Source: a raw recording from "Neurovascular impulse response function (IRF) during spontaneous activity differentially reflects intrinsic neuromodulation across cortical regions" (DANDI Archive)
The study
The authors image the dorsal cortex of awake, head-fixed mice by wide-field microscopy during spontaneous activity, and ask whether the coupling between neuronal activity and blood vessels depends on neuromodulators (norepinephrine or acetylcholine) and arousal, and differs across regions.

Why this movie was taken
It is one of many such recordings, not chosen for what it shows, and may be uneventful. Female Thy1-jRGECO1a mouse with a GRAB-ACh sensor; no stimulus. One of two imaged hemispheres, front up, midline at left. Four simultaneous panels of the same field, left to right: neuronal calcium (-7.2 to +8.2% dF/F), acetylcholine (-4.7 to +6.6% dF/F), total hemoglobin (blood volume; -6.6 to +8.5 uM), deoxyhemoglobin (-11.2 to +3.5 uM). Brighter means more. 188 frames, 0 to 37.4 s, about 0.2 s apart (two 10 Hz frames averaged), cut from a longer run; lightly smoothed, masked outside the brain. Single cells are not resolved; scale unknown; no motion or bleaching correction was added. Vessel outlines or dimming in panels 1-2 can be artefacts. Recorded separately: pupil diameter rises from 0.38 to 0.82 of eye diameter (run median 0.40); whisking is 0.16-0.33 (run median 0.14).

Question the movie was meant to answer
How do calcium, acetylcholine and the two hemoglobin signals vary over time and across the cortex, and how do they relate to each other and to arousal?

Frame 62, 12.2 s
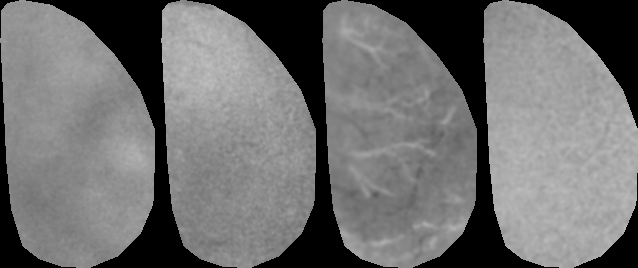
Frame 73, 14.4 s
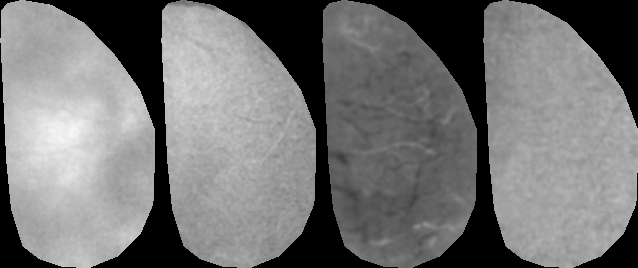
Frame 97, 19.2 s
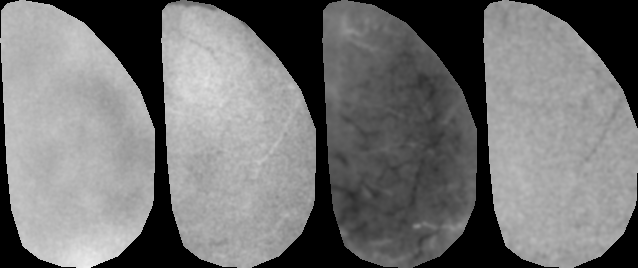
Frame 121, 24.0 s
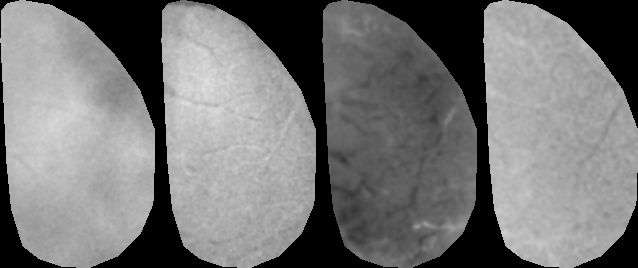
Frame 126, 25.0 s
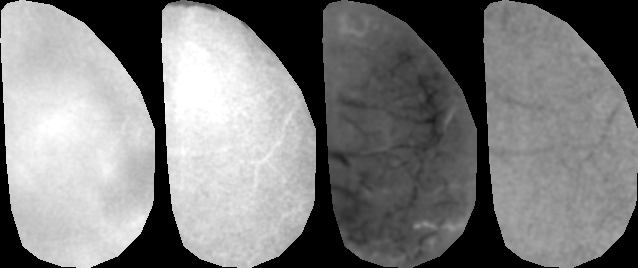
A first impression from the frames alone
Veins empty selectively with central-medial bursts, whereas another volume dip spares them. Seen: at 14.4 s the anterior transverse vein turns volume-poor and is near neutral again by 14.8-16.0 s; both transverse veins are volume-poor at 22.4 s, partly recover by 24.0 s, and empty again at 25.0-26.6 s, most strongly at 26.6-27.6 s. These times accompany or closely follow the central-medial bursts at 14.4, 21.6-22.0, 25.0 and 26.6 s. At 17.0 s, with no such burst, tissue and lateral cortex lose volume but the veins remain visibly richer than their surroundings. So the dips seem to be of two kinds, venous and tissue or arterial, which the notes treat mostly as one constriction. Inference: venous emptying may be mechanical, for example from body-muscle contraction changing intracranial or venous pressure, while the other kind is vascular tone. Midline veins losing blood at locomotion onset is reported in other mice (PMC11931294, cited in the summary).

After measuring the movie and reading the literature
Midline veins lose blood briefly during cortical arousal
As an awake mouse became more aroused, veins draining to the brain's midline lost blood mostly as part of a slow brain-wide fall in blood volume, with some faster drops that may reflect body movement or image motion.

Tests that would decide the mechanism could not be run: no raw images, body-motion trace, flow or pressure was available. The test of burst selectivity came out mostly against it.

The first reader proposed that midline-draining veins empty selectively with central-medial calcium bursts, while another dip at 17 s spares them. The timing holds: vein-minus-tissue total hemoglobin is near zero at 14.4 s in the anterior vein, negative at 22 s, partly recovered at 24 s and deepest at 27.6 s (about -1.3 uM), but about +0.9 uM at 17 s.

Selectivity does not hold. Vein contrast follows tissue volume at r = 0.94, and only 1 of 5 burst-time dips exceeds one residual SD. Calcium bursts chosen blindly give no significant vein dip here, although 0.4 s changes correlate weakly (r = -0.22; lateral calcium 0.01). The 17 s frame is a genuine exception (about 3.3 SD), with a lateral, parenchymal map, but it is one event and the veins still lost 1.7-1.9 uM.

The slow dips look like the venous part of an arousal-linked fall in blood volume: vein deoxyhemoglobin rises in 3 of 3 here and in 18 of 23 in the other movies, as lower inflow would predict. Flow itself is untested.

I first thought vein deoxyhemoglobin divided the venous dips into two classes, because it falls at 14.4 and 25.0 s. A blind test did not support that: it falls in 2 of 7 fast drops, and it largely follows tissue deoxyhemoglobin. What survives is a spatial pattern: midline tissue deoxyhemoglobin falls relative to lateral in 7 of 7 fast vein drops here and in 29 of 32 over four movies from three mice, but in only 3 of 12 in two other mice, one with a poor vein mask.

Pressure or movement displacing venous and dural blood is the leading guess for the fast drops (about 50%). Image motion is a serious rival: some profiles are partly antisymmetric. Processing could contribute: hemoglobin comes from a fixed path-length conversion, frames are averaged in pairs and smoothed, blurring sub-0.2 s events, and the clip is one 37 s excerpt chosen where the pupil varies most, dominated by a slow trend that alone yields high correlations.

The source record reports arousal-linked vasoconstriction, not veins. Fast draining-vein blood loss at locomotion onset is published (PMC11931294). New, at most, is the midline deoxyhemoglobin pattern beside slow emptying. A full run with raw reflectance and accelerometer would test it.

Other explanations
1. One graded vascular-tone response explains all dips (about 30%). For: r = 0.94; vein deoxyHb follows tissue deoxyHb (r about 0.8); 14.4 s is near noise. Against: the 17 s residual of 3.3 SD and its different map; the midline pattern of fast drops.

2. Brain motion or defocus (about 30% as the main cause of fast events; contributes in about half). For: no motion correction; antisymmetric profile parts are sizeable (posterior total Hb at 14.4 s: 0.15 vs symmetric 0.11; 2.0-2.6 s: 0.45 vs 0.63). Against: slow events are symmetric (0.07 vs 0.75 at 22.4 s) and 14.4 s deoxyHb is mainly symmetric (0.09 vs 0.25). Raw-image registration could not be run.

3. Fluorescence/absorption crosstalk (about 5-10%). Against: calcium-change maps correlate only -0.04 to -0.18 with Hb changes at 14.4 and 25.0 s. For: ACh-change maps correlate -0.65 and -0.56 with deoxyHb change, probably hemoglobin altering the green channel or shared arousal.

4. Fixed path-length conversion over vessels (about 20% contribution to amplitude, inference): could produce much of r = 0.94, but not the 17 s exception.

5. Active contraction of vein or sinus rather than outside pressure (about 15% for fast events): not separable.

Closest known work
PMC11931294 (opened): nearest. Locomotion evokes a fast total-Hb fall in large veins draining to the sagittal sinus and in meningeal veins, before the arterial rise (2343 events, 40 mice). Same: vessels, direction, speed, proposed space-saving/pressure idea. Differs: triggered on locomotion, no calcium or ACh; the passages read show no midline deoxyHb gradient and no slow arousal-related emptying.

PMC4181491 (not opened; abstract in search): most dural vessels constrict during locomotion. Other vessels and method.

PMC8802326 (opened, passages): locomotion, and even twitches, raise intracranial pressure, and veins change diameter passively with pressure. Supports the mechanism only.

PMC11177117 (opened, passages): matching set-up, no vein result in those passages.

Left as new: only the accompanying midline deoxyHb fall and the comparison with slow arousal-related emptying, in a limited search.

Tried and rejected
- Selective emptying with bursts: rejected for 4 of 5 burst times after regressing out tissue volume.
- Two vein classes split by vein deoxyHb sign, my first reading: failed the blind test, 2 of 7 fast drops here; fast drops with falling vein deoxyHb elsewhere 3/9, 3/6, 1/5, 7/10, 1/7.
- Calcium-burst-triggered averages: significant in 1 of 6 movies; calcium-vein derivative correlations are negative in 4 of 6, about 0 in 2.
- Joint vein/midline detection for the maps: circular; replaced by a check.
- Absolute sparing at 17 s: rejected, about 1.7-1.9 uM lost.
- Mouse 293 mask: paired opposite-sign edges; uninformative.
- Saturation: about 0.2% of pixels at each end; the midline deoxyHb patch at 2.4 s is at the floor, so that size is a lower bound.
- Could not be run: raw-image registration, accelerometer or locomotion alignment, whole-run test, flow, vein diameter, EMG, pressure.

